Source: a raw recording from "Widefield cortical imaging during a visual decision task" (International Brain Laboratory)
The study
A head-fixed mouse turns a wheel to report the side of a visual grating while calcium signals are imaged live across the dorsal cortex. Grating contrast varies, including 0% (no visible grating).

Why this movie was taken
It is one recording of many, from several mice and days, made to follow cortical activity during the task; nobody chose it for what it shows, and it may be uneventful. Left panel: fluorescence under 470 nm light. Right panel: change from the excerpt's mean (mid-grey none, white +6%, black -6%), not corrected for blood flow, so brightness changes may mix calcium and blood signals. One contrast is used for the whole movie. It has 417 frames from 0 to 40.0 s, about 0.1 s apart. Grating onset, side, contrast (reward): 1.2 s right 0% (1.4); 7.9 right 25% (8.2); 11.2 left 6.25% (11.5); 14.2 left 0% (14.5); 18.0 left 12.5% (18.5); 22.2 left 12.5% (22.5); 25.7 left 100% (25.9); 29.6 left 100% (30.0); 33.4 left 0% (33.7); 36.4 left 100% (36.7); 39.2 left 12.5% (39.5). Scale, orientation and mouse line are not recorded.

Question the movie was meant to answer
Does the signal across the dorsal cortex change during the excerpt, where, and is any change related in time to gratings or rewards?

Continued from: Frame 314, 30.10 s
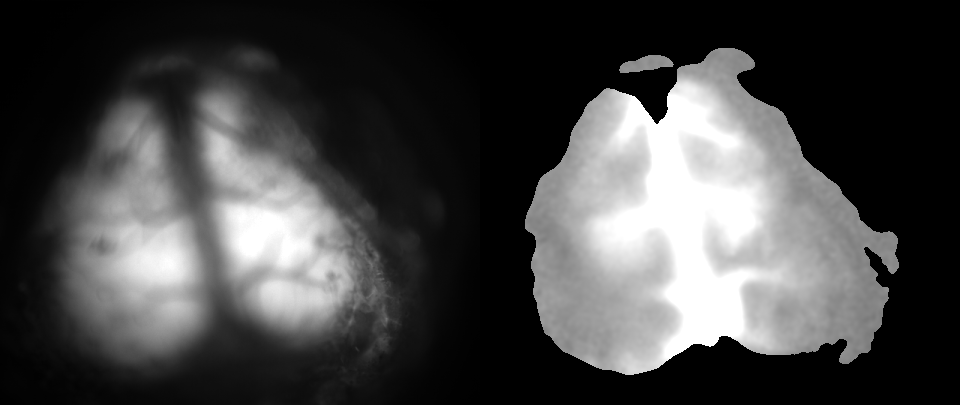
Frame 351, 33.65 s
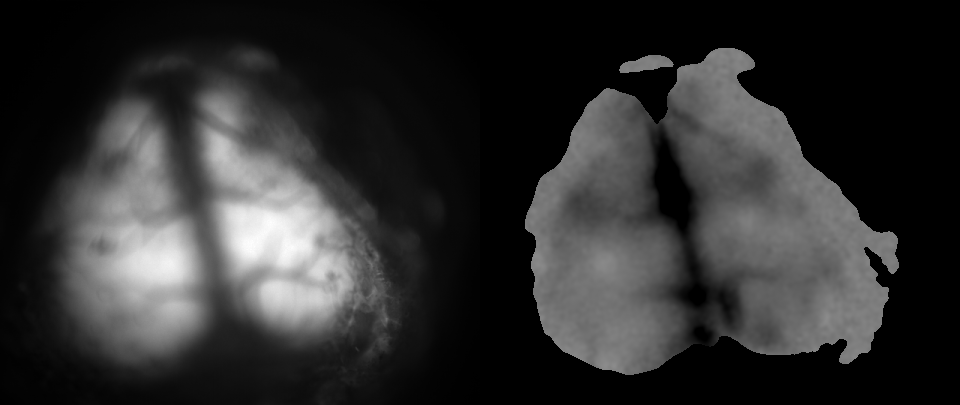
Sensorimotor and then posterior association cortex are active around and after the 30.0 s reward, before blood probably dims anterolateral cortex and the sinus fills for the next trial. By 30.38 s anterolateral foci near +6% stand out on both sides beside the mid-hemisphere patches, as calcium entry during licking could produce. By 31.25 s, with the sinus slightly dark, two compact foci in one hemisphere, diffuse central cortex opposite and posterolateral patches on both sides brighten, which fits licking or arousal.

A dark anterolateral focus nears -6% by 32.40-32.50 s, with a weaker partner opposite, two seconds after bright foci occupied the same places. That delay fits inflowing blood, perhaps with quieting. It largely lifts by 33.08 s.

The sinus and tributaries are strongly dark by 33.08 s, before the 0% trial, and still dark at 33.65 s, just before reward. This matches the previous pre-trial plateau and my stillness guess. At 33.65 s small mid-hemisphere areas on both sides have begun to rise by about 1% while the sinus is still dark, perhaps movement-related calcium. Posterior cortex shows no distinct response.

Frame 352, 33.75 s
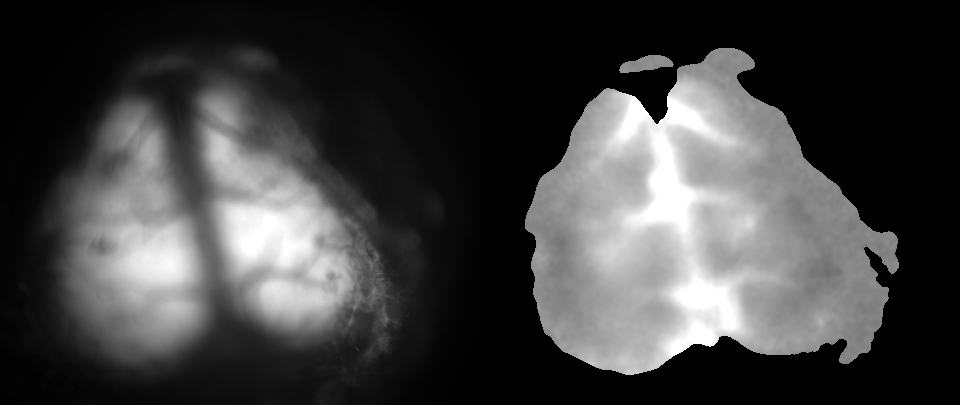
The sagittal sinus and its tributaries probably lose light-absorbing blood abruptly, or the brain moves in depth, ending the dark pre-trial plateau as the 33.7 s reward arrives. In 0.1 s the sinus goes from about -9% to +10%, and veins that were dark, including the posterior branch beside it, become bright. A brain moving in depth could do this too, because defocus would spill light from bright cortex into the dark vessels. The trial offered no visible grating, so a visual drive is not needed; the end of stillness in a wheel turn or bracing remains my guess, and reward falls too close to be ordered.

Cortex away from veins also rises modestly, lifting the anterolateral dark foci towards their mean, perhaps partly through calcium entry. Faint mid-hemisphere patches continue a rise that had begun by 33.65 s, before the sinus moved, so sensorimotor activity probably contributes to them, as before the 30.10 s flash. Posterior cortex shows no separate response.

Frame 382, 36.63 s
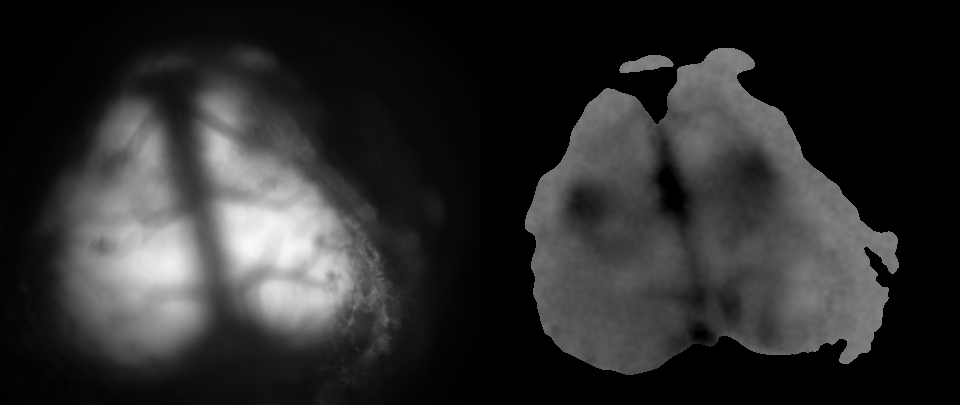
Sensorimotor cortex becomes active soon after the 33.7 s reward, then the same territory dims before the next trial. At 34.23 s, with the sinus flash at its widest, a lateral focus exceeds +6% in one hemisphere and a broader anterolateral arc brightens opposite, probably calcium entry during licking. Both weaken by 34.71 s. By 35.19 s, with the sinus already dark, paired patches brighten nearer the midline and further back, so activity probably passes to other body areas, perhaps trunk or hindlimb.

Between 35.67 and 36.15 s anterior and lateral cortex darkens on both sides, and near 36.44 s it is deepest at the early foci, a little over two seconds after they lit up. That delay fits local blood inflow, but the simultaneous plunge of the sinus suggests venous filling, brain movement or quieting too.

The spots and sinus remain dark at 36.63 s, 0.2 s into the 100% grating, again matching the pre-reward plateau. Most posterior cortex sinks by a further 0.5% or so, but a small lateral part in one hemisphere does not, a slight one-sided difference like those in the two earlier 100% trials. A weak visual response is possible, though it is no larger than spontaneous changes in a single trial.

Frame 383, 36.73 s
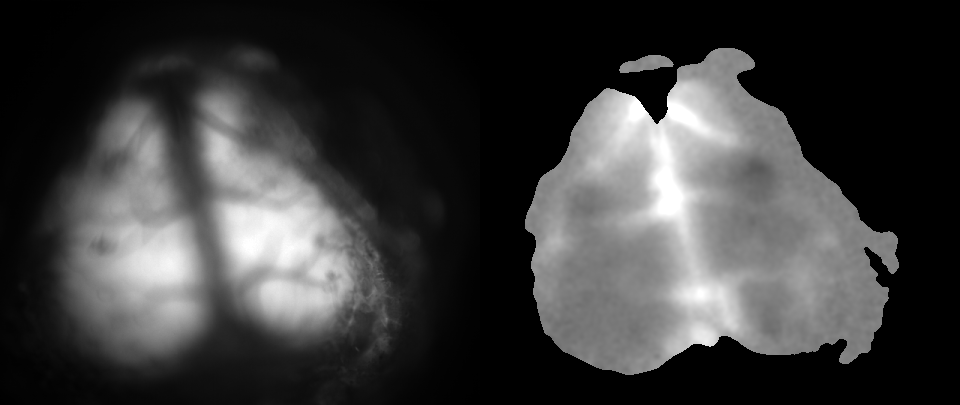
The sagittal sinus and its tributaries probably lose light-absorbing blood abruptly, or the brain shifts in depth, ending the dark plateau as the 36.7 s reward arrives. Within 0.1 s the sinus goes from below -6% to beyond +6% in mid-course and less strongly further back, while anterior veins on both sides and the posterior vein beside it brighten. The same flip followed the 0% grating at 33.75 s, so visual drive does not explain it; a wheel turn or bracing remains my guess, with reward too close to be ordered.

Cortex between the veins rises from a few percent below its mean to near it on both sides, perhaps partly through calcium entry. The paired anterolateral dark spots rise too but remain below their surroundings, one only faintly, so some local blood excess or quieting probably persists beneath the widespread event. Posterior, probably visual, cortex rises equally on both sides in this step, so the slight one-sided difference that built up just before is neither strengthened nor lost; this uncorrected signal could hide a modest response.

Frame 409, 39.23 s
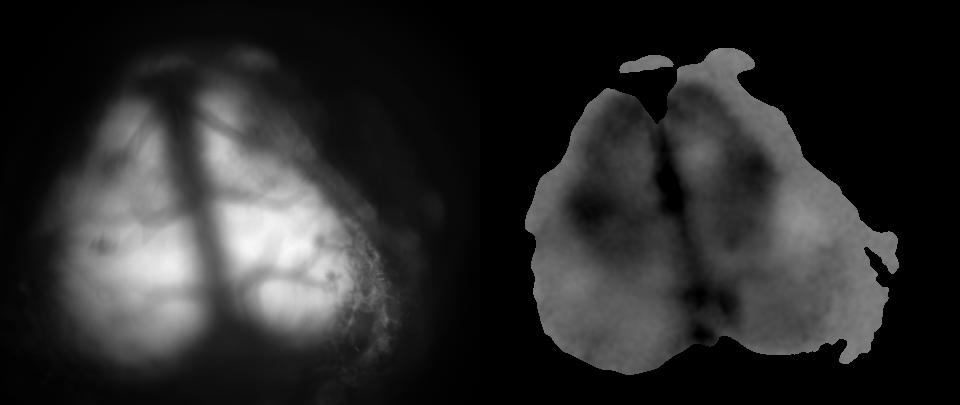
Sensorimotor cortex runs through another post-reward sequence of activity and then dimming, and the next trial arrives during the dim phase. At 37.12 s, 0.4 s after reward, anterolateral arcs brighten on both sides, more strongly in one hemisphere, as calcium entry during licking could produce. The sinus flash falls to a few percent by 37.60 s, yet a lateral focus persists, which supports a neuronal contribution; the sinus then flares again for one frame at 37.69 s. By 37.98 s broad central patches brighten in both hemispheres while the sinus is already dark, so activity probably passes to other body areas or arousal rises.

Most of this fades by 38.37 s. Paired dark areas then form by 38.85 s near the early arcs, 1.7 s after them, and deepen by 39.23 s. Local blood inflow fits, perhaps with quieting or venous filling, because the sinus also passes -6%. Posterior and far lateral cortex dims much less, which argues against a lighting change.

The final 12.5% grating has only just appeared at 39.23 s, so it cannot explain this darkness, which again matches the pre-trial plateau.

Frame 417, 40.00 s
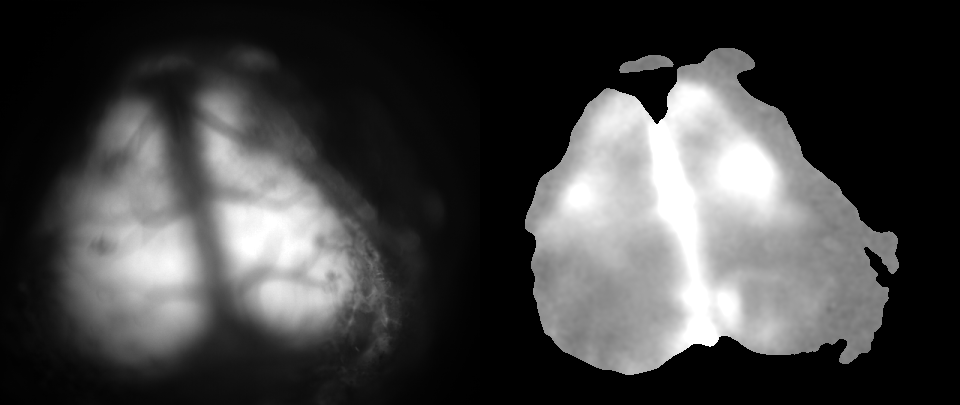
Sensorimotor cortex becomes active on both sides after the last reward, following a venous or mechanical event that starts before it. By 39.33 s, about 0.1 s after the 12.5% grating and before the 39.5 s reward, the sinus has already risen from below -6% to near its mean. Reward therefore cannot start this flip, and an early wheel movement or bracing remains my guess. The sinus and its tributaries exceed +6% by 39.52 s.

The anterolateral dark spots lift more slowly, then brighten: one hemisphere's focus emerges at 39.71 s, and its partner matches it by 39.90 s. At 40.00 s the tributary flash has faded, leaving a shrinking focus on the first side and a large round one opposite. Their delay and independence from vessels fit calcium entry, probably during licking, as after earlier rewards.

Posterior cortex shows no distinct grating response; its bright spot beside the sinus lies on the vein. In this excerpt, activity follows trials and probably movement more clearly than contrast.

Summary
The dorsal cortex turns sensory input and internal state into action. Neurons take up calcium as they fire, and active tissue then draws in blood, which absorbs 470 nm light. In this mouse, sensorimotor cortex was repeatedly active on both sides around and after rewards. Anterolateral foci usually stood out within 0.2-0.6 s of reward (8.46, 11.73, 22.79, 26.25, 30.38, 34.13, 37.12, 39.9 s), probably during licking or other movement. Other bursts had no trial near them (6.15, 17.12, 25.0 s). Activity sometimes moved to more medial or posterior cortex (13.37, 35.19, 37.98 s), and at 29.90-30.00 s medial patches led. Much the same territory often dimmed about two seconds after brightening (10.29, 28.1, 32.4, 36.4 s), which fits inflowing blood, perhaps with neuronal quieting.

Over this ran a larger venous or mechanical rhythm. The sagittal sinus was dark before every trial, by roughly 6-11%, and flipped to beyond +6% around choice and reward in all eleven.

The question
Yes for trials, weakly for gratings. The signal changes most in the sinus and its veins and in paired anterolateral, probably sensorimotor, cortex. The sinus starts to rise 0.1-0.35 s after grating onset, and clearly before reward at 18.27, 22.40, 29.90 and 39.33 s, so reward is not its trigger. It flips equally after 0% contrast (33.75 s) and 100% (36.73 s). In another recording of this mouse, all five error trials, which bring no reward, show the same flip. In a second mouse that waited about 4-7 s on some trials, the flip came with the response and not the grating. Brief flashes also occur without a trial (5.67, 16.83, 20.77, 24.52, 28.37 s).

No strong grating response appears. A small lateral patch of posterior, probably visual, cortex in one hemisphere gained about 0.3% over its surroundings before the flip in all three 100% trials (25.87, 29.81, 36.63 s), while its opposite partner did not. The focus lies close to one that followed 100% left gratings in another session. Three trials, and an interval of 0.3 s or less before the flip, make this suggestive only. Uncorrected blood signal could hide more.

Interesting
1. The sinus darkens before trials, then flips within one to three 0.1 s frames. Its raw signal swings from about -10% to +20%, while the image moves sideways by less than 0.2 pixel and tissue outside the window stays constant, so sideways motion or stray light is unlikely. Stillness ended by movement could do this, through venous blood loss, as in large draining veins at locomotion onset (PMC11931294), or displacement in depth. I am confident of the pattern, but unsure of the cause. Wheel and video records, a calcium-independent channel and depth tracking would test it.

2. Activity may pass from anterolateral to more medial and posterior cortex within about a second (12.88-13.37, 34.23-35.19, 37.12-37.98 s), but medial patches came first, before reward and before the sinus flipped, at 29.90 s. This could separate a limb or trunk movement at the choice from later licking. I am moderately sure of the order, less of its meaning. Blood-corrected signals aligned to an atlas and to licking and limb tracking would help.

3. The small one-sided posterior rise after full-contrast gratings may be a visual response largely masked by the movement-related event that follows within 0.3 s. My confidence is low. Averaging many left and right 100% trials with late responses, after blood correction, would test whether it switches hemisphere with the grating.

